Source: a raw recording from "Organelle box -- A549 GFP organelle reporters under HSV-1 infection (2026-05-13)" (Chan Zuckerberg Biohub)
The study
Live human lung adenocarcinoma A549 cells, each well carrying one of eight GFP-tagged organelle markers, are filmed either uninfected or after adding mCherry-tagged herpes simplex virus 1 (HSV-1) at MOI 3. The collection was made to follow organelles, cell shape and nuclei alongside the virus signal.

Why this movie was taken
It is one of 16 infected fields with this marker; 9 uninfected fields (well A3) are the controls. Four panels show one field. Top left: GFP-tagged LAMP1, a lysosome marker (maximum projection, which may miss part of the cells' depth). Top right: label-free phase reconstructed from brightfield, one plane. Bottom left: the virus's mCherry, which reports infected cells, one plane. Bottom right: Hoechst (DNA), one plane. Spinning-disk confocal, 0.352 µm per pixel. Eight frames, 3 h apart, 0 to 21 h after virus was added; cells can move, divide or detach unseen between frames. Fluorescence is shown at gamma 0.7 with fixed contrast, and the brightest parts can saturate. Bleaching, drift and focus are uncorrected. The field was not chosen for what it shows.

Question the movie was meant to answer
Do the LAMP1 signal, cell shape and attachment, nuclei and virus mCherry change over 21 h after virus is added, and if so when and in which cells?

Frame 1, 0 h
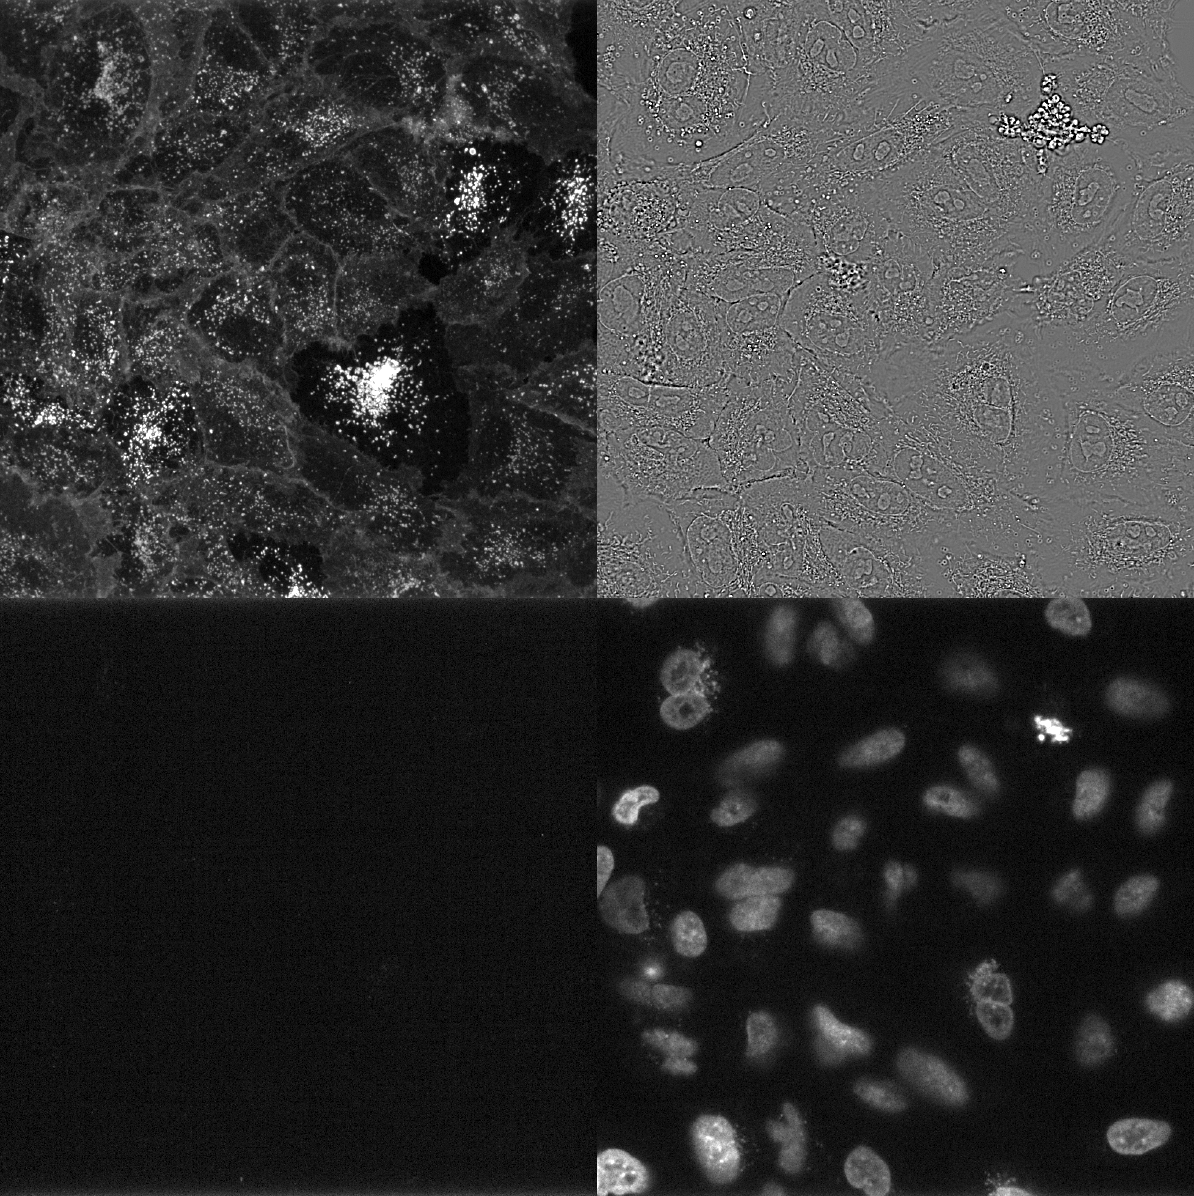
These A549 cells form a nearly continuous, well-spread epithelial sheet, and at 0 h they show no detectable infection: no cell body carries virus mCherry. A few barely visible specks lie over the brightest lysosomes; uninfected cells with similarly bright LAMP1 show the same faint excess, so this is probably lysosomal autofluorescence or GFP crosstalk. Silence is expected, since HSV-1 must first fuse with the cell, travel along microtubules to a nuclear pore and begin expressing genes before its reporter can accumulate. The experiment asks what that programme, which takes over the nucleus and remodels membranes, does to lysosomes, adhesion and nuclei.

LAMP1 is a membrane glycoprotein of late endosomes and lysosomes, some of which reaches the surface on its way there. Most cells show both pools, with scattered puncta plus a faint haze that brightens along cell borders. A few cells differ, packing very bright lysosomes beside the nucleus with almost no surface haze; they probably express or sort the tagged protein differently, and this precedes any viral effect. The brightest is binucleate, and Hoechst-positive specks lie by its nuclei, possibly dye held in lysosomes.

Most nuclei are smooth ovals, and phase shows distinct nucleoli, so nuclear organisation looks intact. One cluster of blebs with condensed, fragmented DNA is probably an apoptotic cell, so some death predates infection and must not be credited to the virus.

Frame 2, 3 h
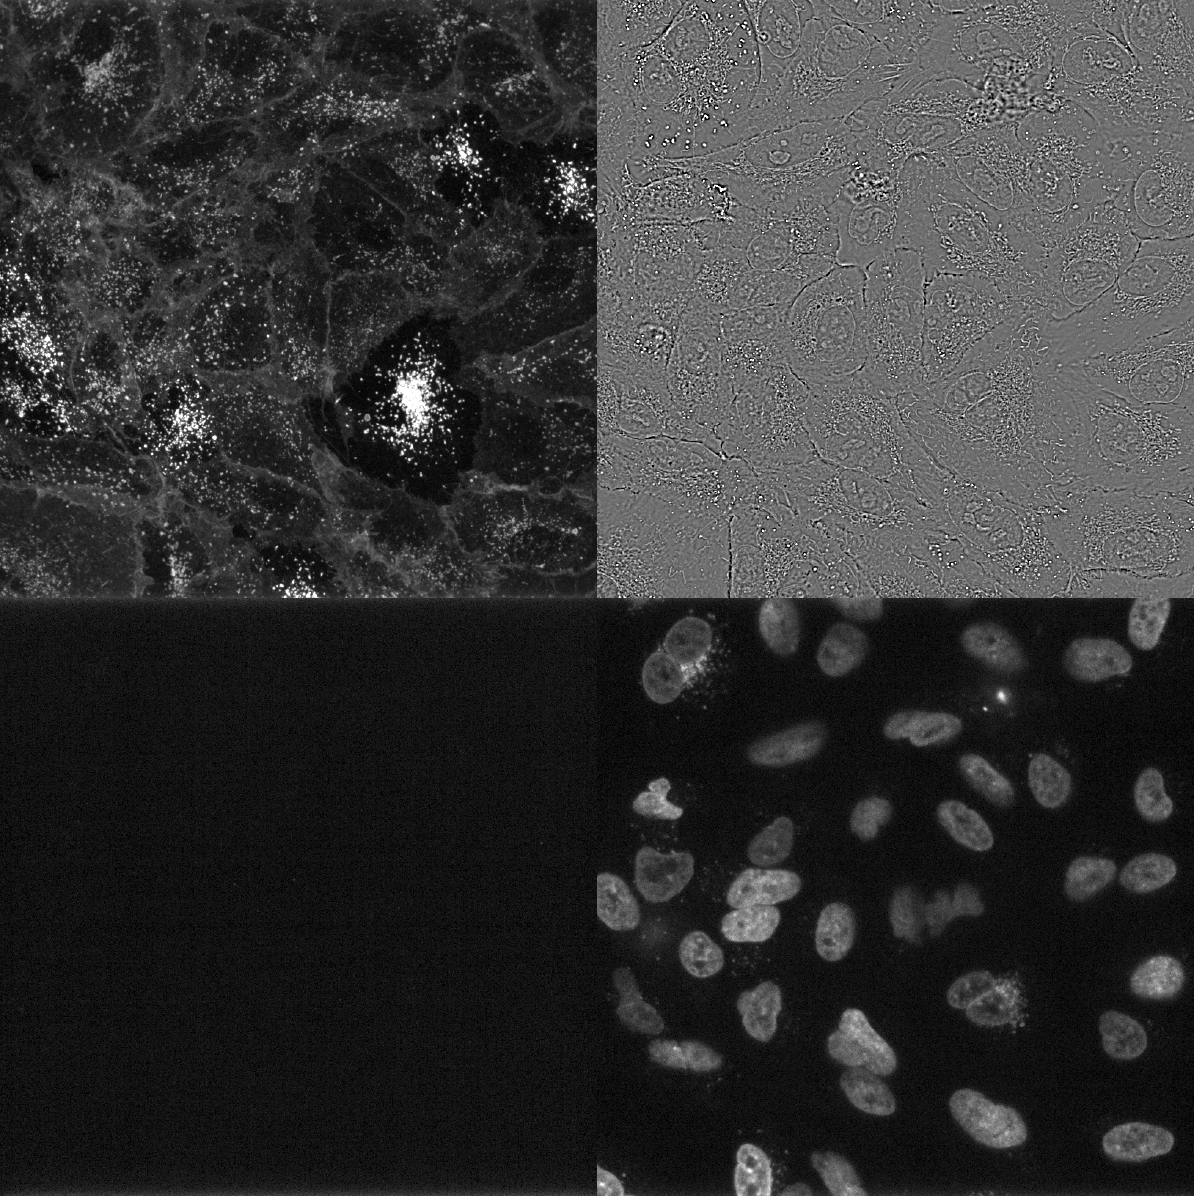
At 3 h the sheet still behaves like a healthy epithelium. Virus mCherry remains at background, so no cell has made detectable reporter. In other cells HSV-1 can be expressing its first genes by now, but mCherry must also accumulate and mature, so this silence does not exclude entry.

The cells stay spread and in contact while shifting their positions. Their LAMP1 still divides into scattered lysosomes and surface haze, and the few very bright cells keep their perinuclear packing. In the brightest binucleate cell, the Hoechst specks move from one side of the nuclei to another together with the densest LAMP1 cluster; this strengthens the idea that lysosomes hold the dye.

Nuclei remain mostly oval with clear nucleoli. Their sharper chromatin probably reflects better focus rather than viral remodelling. The apoptotic cluster has lost most of its in-plane condensed DNA, leaving a flatter patch of debris; it may have disintegrated, drifted or been taken up by neighbours.

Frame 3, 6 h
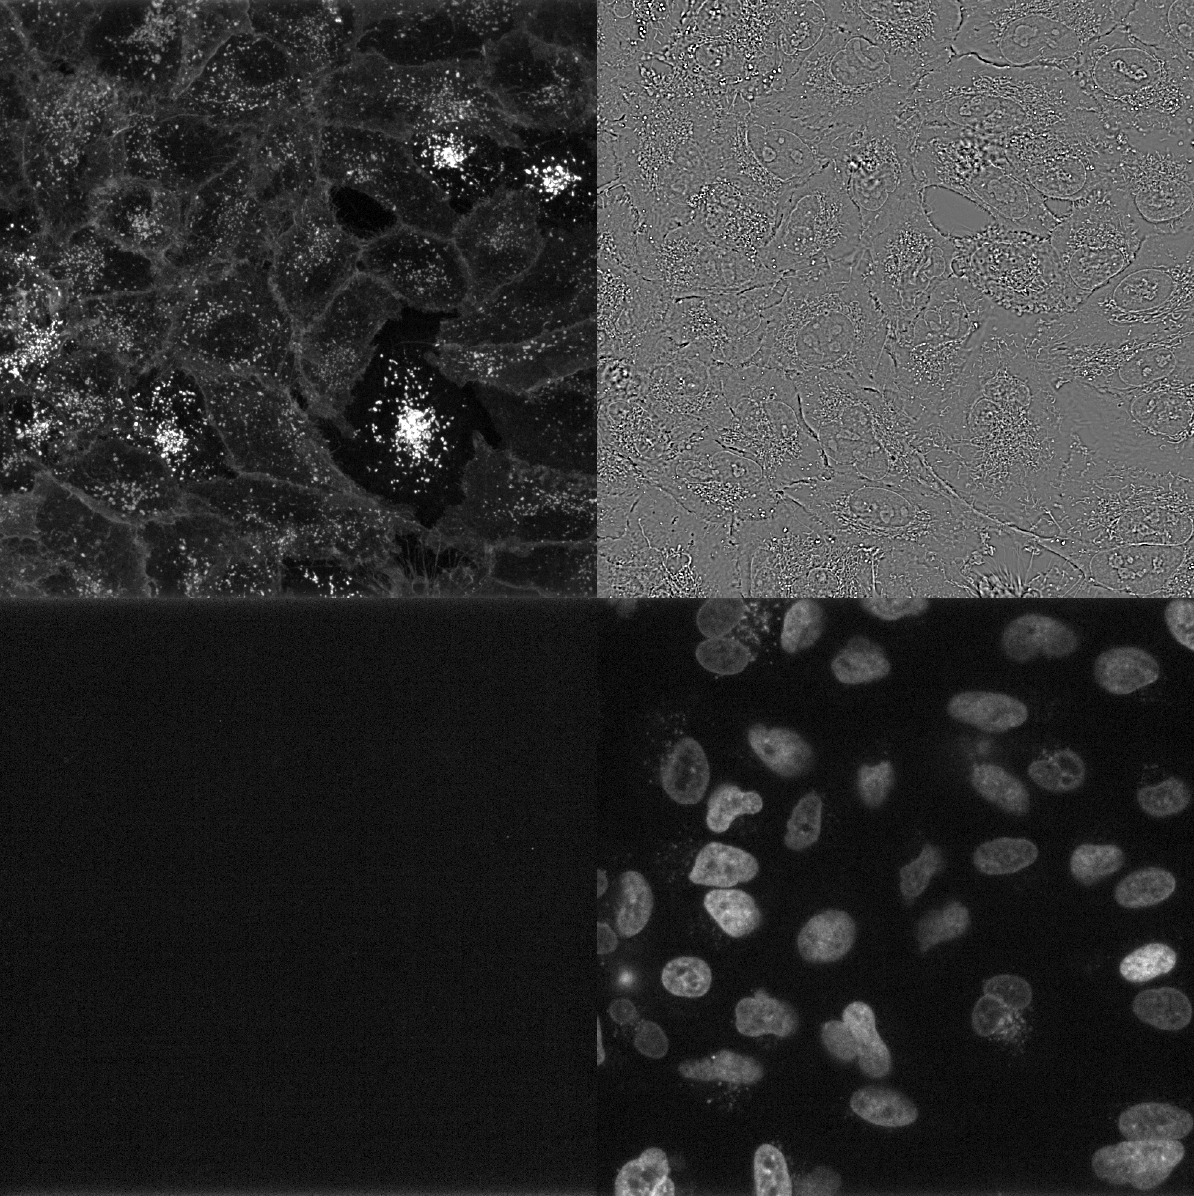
At 6 h the infection is still silent by its reporter, because virus mCherry stays at background in every cell. HSV-1 reporters often become visible within about this time in other permissive cells, so few productive infections, slow reporter build-up or low sensitivity are all possible.

The first hint of infection may instead be nuclear. The nucleus beside the packed lysosomes of the upper bright-LAMP1 cell near the new gap has one large and one small DNA-poor void behind a thin rim, larger and emptier than the nucleolar holes of its neighbours. Early replication compartments would look like this, but it is a single nucleus, and uninfected nuclei occasionally look rimmed too. Other nuclei keep their texture and nucleoli.

Adhesion also shifts, but only locally. The sheet has opened a smooth-edged oval gap with no LAMP1 haze or phase texture, and at the lower border a cell has drawn in, leaving LAMP1-lined retraction fibres. Most of its body lies beyond the field, so whether it is rounding to divide, detaching or simply migrating cannot be told. Ordinary migration and division could do both, so neither can be assigned to virus.

Lysosomes keep their two patterns. In the brightest binucleate cell, nuclei and Hoechst specks reorient, and the specks again follow the LAMP1 cluster. Phase still shows a clump that is probably the apoptotic debris, so it has not fully disintegrated.

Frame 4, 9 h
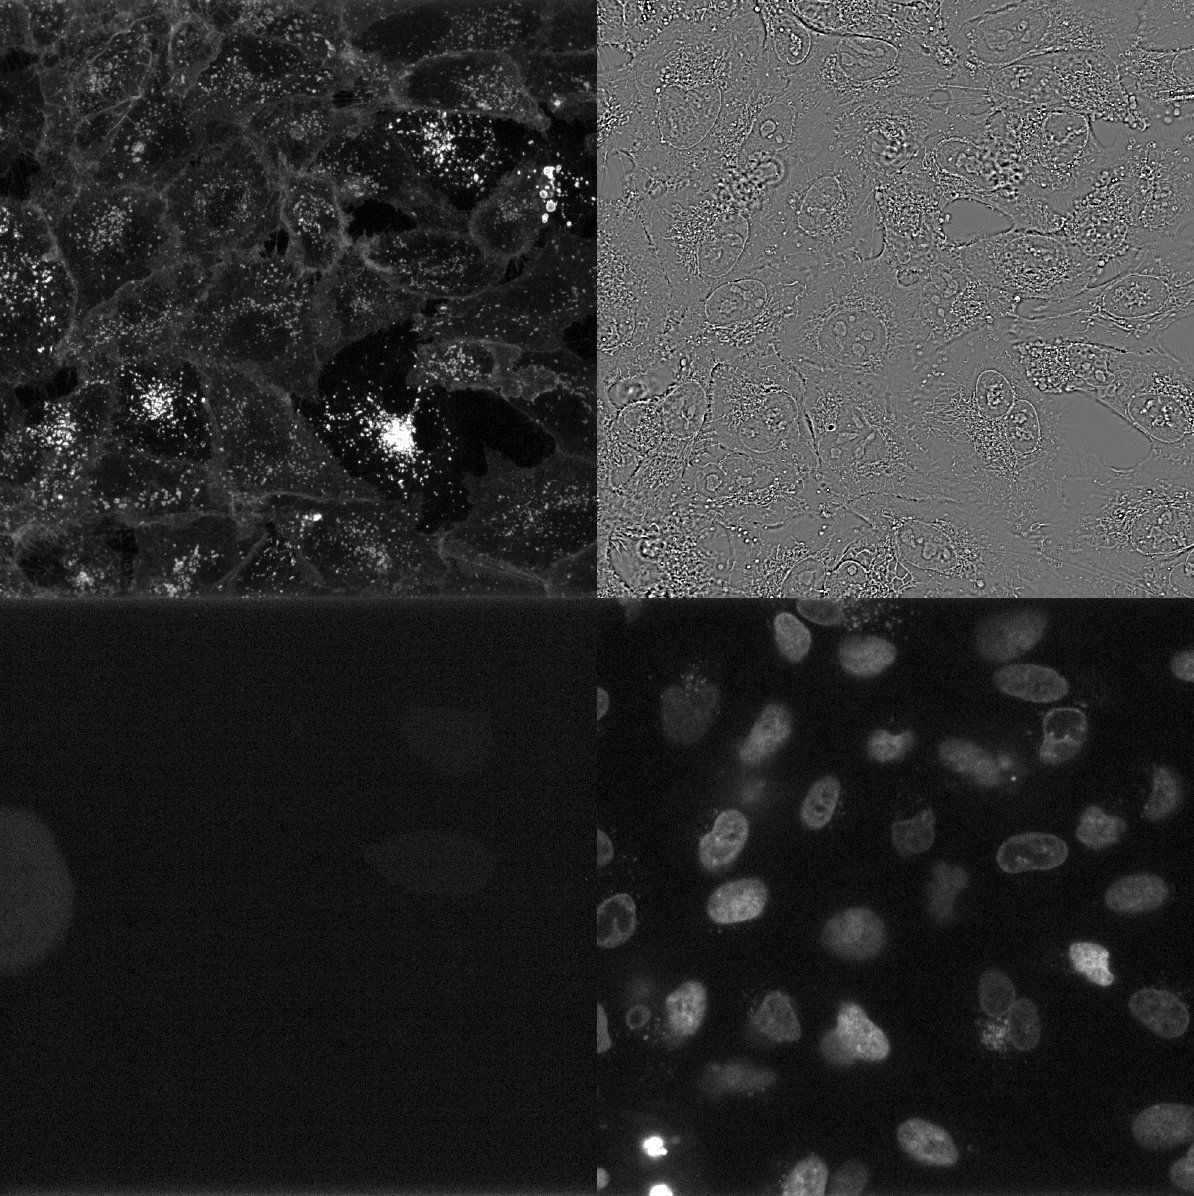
Infection becomes detectable: three cells now carry faint virus mCherry throughout their bodies, so they have accumulated viral reporter. One lies at the left edge; the others flank the older oval gap. Their nuclei show a thin peripheral DNA rim around emptier interiors, consistent with viral replication compartments pushing host chromatin outward. In the upper one, a bright-LAMP1 cell whose nucleus probably already held voids at 6 h, the emptied region is now larger, so visible nuclear change seems to have preceded its reporter.

Lysosomes remain punctate in these cells, without a shared redistribution. The left-edge cell's look more dispersed, if it is the same cell. The brightest binucleate cell remains reporter-negative. A bright-LAMP1 cell at the right edge, also negative, now has swollen, ring-like LAMP1 vesicles by a crescent-shaped nucleus, perhaps from lysosomal stress.

Adhesion loosens further, with a new gap beside the binucleate cell and shrunken neighbours, although the patch of retraction fibres at the lower border has been covered again. Near the lower left, reporter-negative bodies with very compact DNA may be dying or mitotic. Retraction thus extends beyond reporter-positive cells, so background turnover or infection below detection remains possible.

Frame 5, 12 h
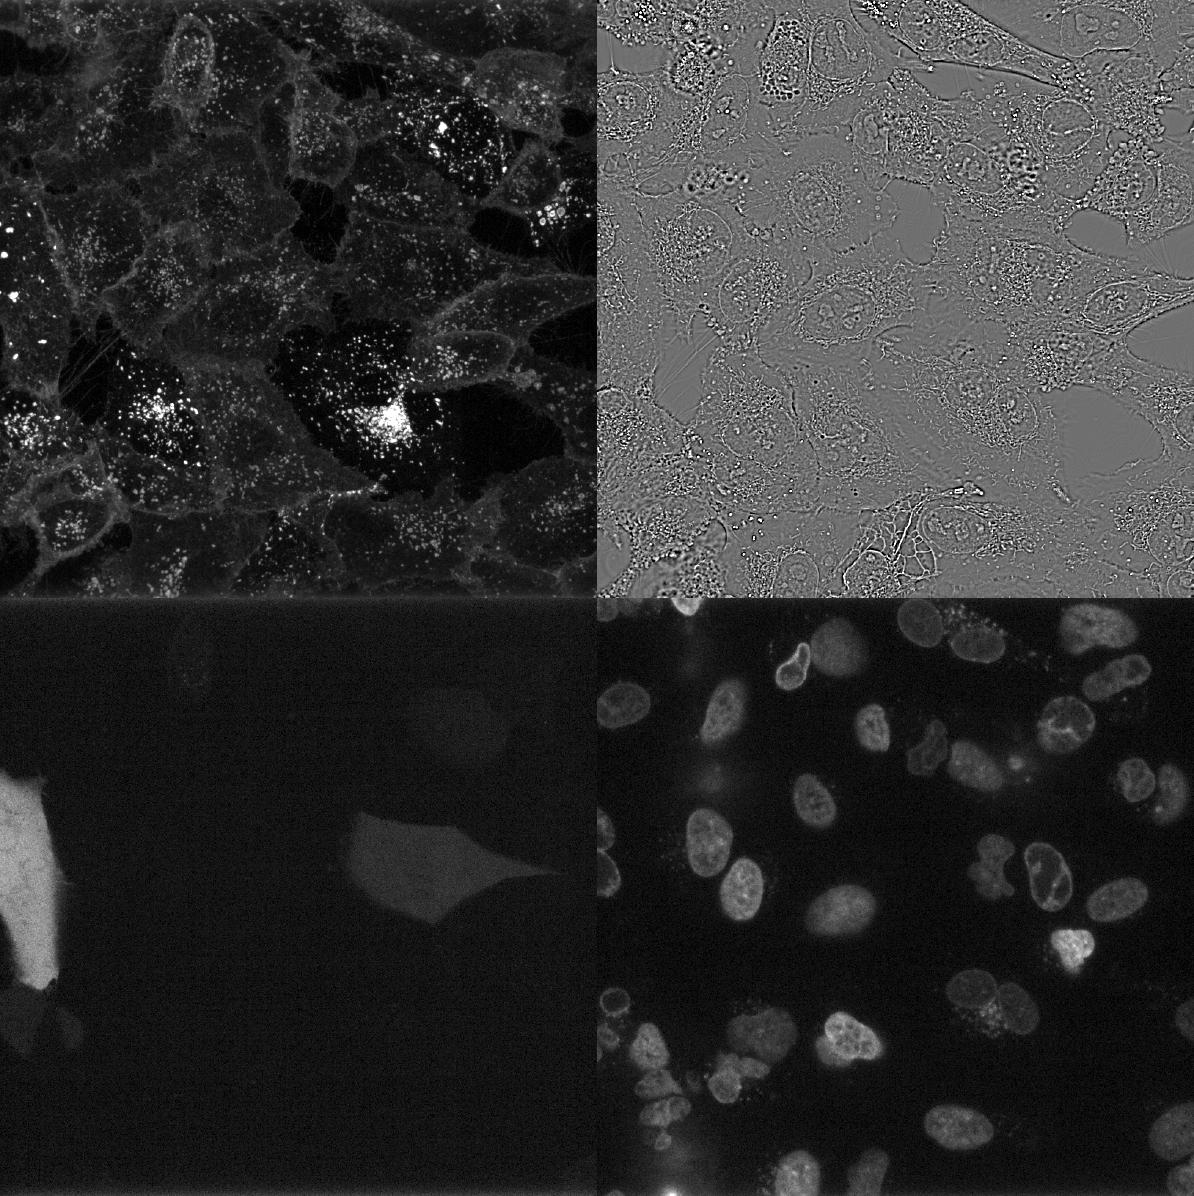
Infection advances asynchronously. The left-edge cell has accumulated virus mCherry about tenfold in 3 h while narrowing into an angular body with retraction fibres. The positive body below the older gap brightens about fourfold and draws out a tapered tail. It has spread rather than contracted: its in-plane area roughly doubles, and it now covers a second, lobed nucleus whose surroundings were reporter-negative at 9 h. Either that neighbour became positive at the same level or the two cells fused. The upper positive cell stays faint, suggesting different start times or viral output. Faint reporter also appears in cells below the left-edge cell and in a compact cell near the top; their proximity does not prove spread.

Nuclear remodelling deepens: in the tapering cell, a DNA rim and strand cross an emptied interior, as expected if replication compartments enlarge and displace chromatin. The compact cell's small nucleus has a similar rim.

LAMP1 is now fewer, larger bodies in the left-edge cell, and part of it clumps in the upper one, perhaps through lysosome fusion or clustering. Reporter-negative cells mostly keep fine puncta, but ring-like vesicles persist in the right-edge cell; infection below detection there cannot be excluded.

Gaps widen beside reporter-negative cells too. Near the lower left, several small nuclear bodies now lie where compact DNA was nearby, possibly reflecting faulty division or fragmentation.

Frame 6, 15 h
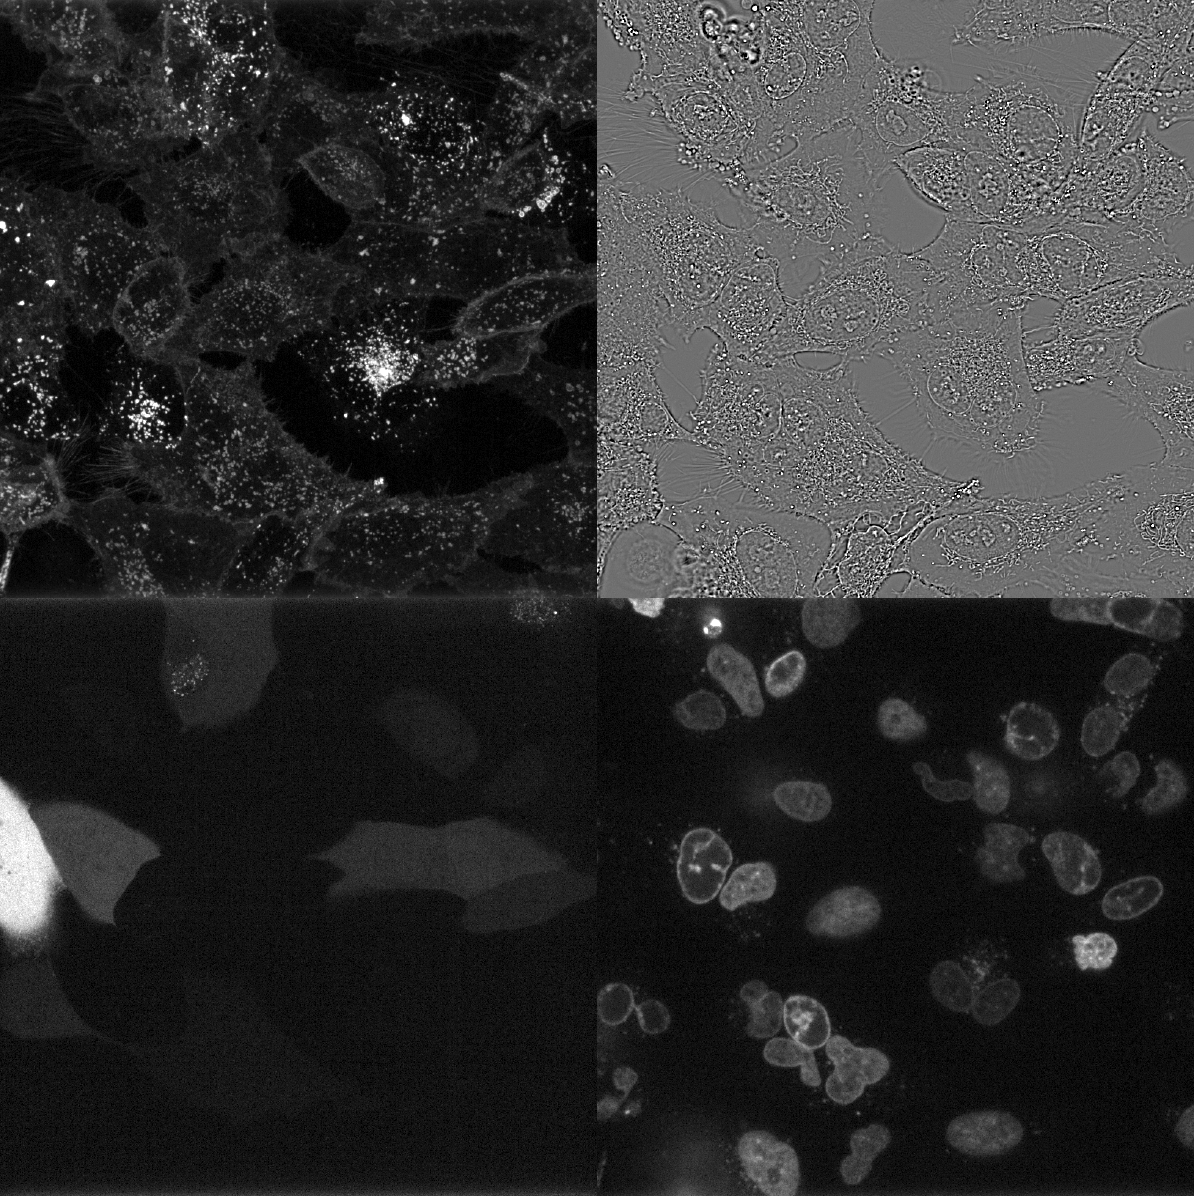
Infection now spreads through the visible population: several cells that lacked detectable virus mCherry at 12 h have accumulated it. Two newly positive cells, one touching the saturated left-edge cell and one beside the tapering cell, also changed from textured nuclei to DNA rims with internal strands. Reporter expression and probable replication-compartment growth therefore emerged within one 3 h interval. Their positions suggest cell-to-cell spread, but slow starts from the original inoculum would look similar.

Near the top, mCherry puncta overlie two rimmed nuclei, perhaps reporter or viral protein gathered in nuclear assemblies, while a neighbouring cell brightens diffusely.

The left-edge cell becomes more rounded and keeps a few large LAMP1 bodies; most newly positive cells still have dispersed puncta, so lysosome coarsening is not an obligatory early step. The tapering body has lengthened, and its two nuclei lie in halves of nearly equal reporter separated by a faint step. Two abutting cells with similar output fit this better than one cell that contracted and recovered, although recent fusion remains possible.

Gaps widen to about 6% of the field, including around the reporter-negative binucleate cell. Near the top, condensed DNA beside refractile blebs suggests death without detectable reporter.

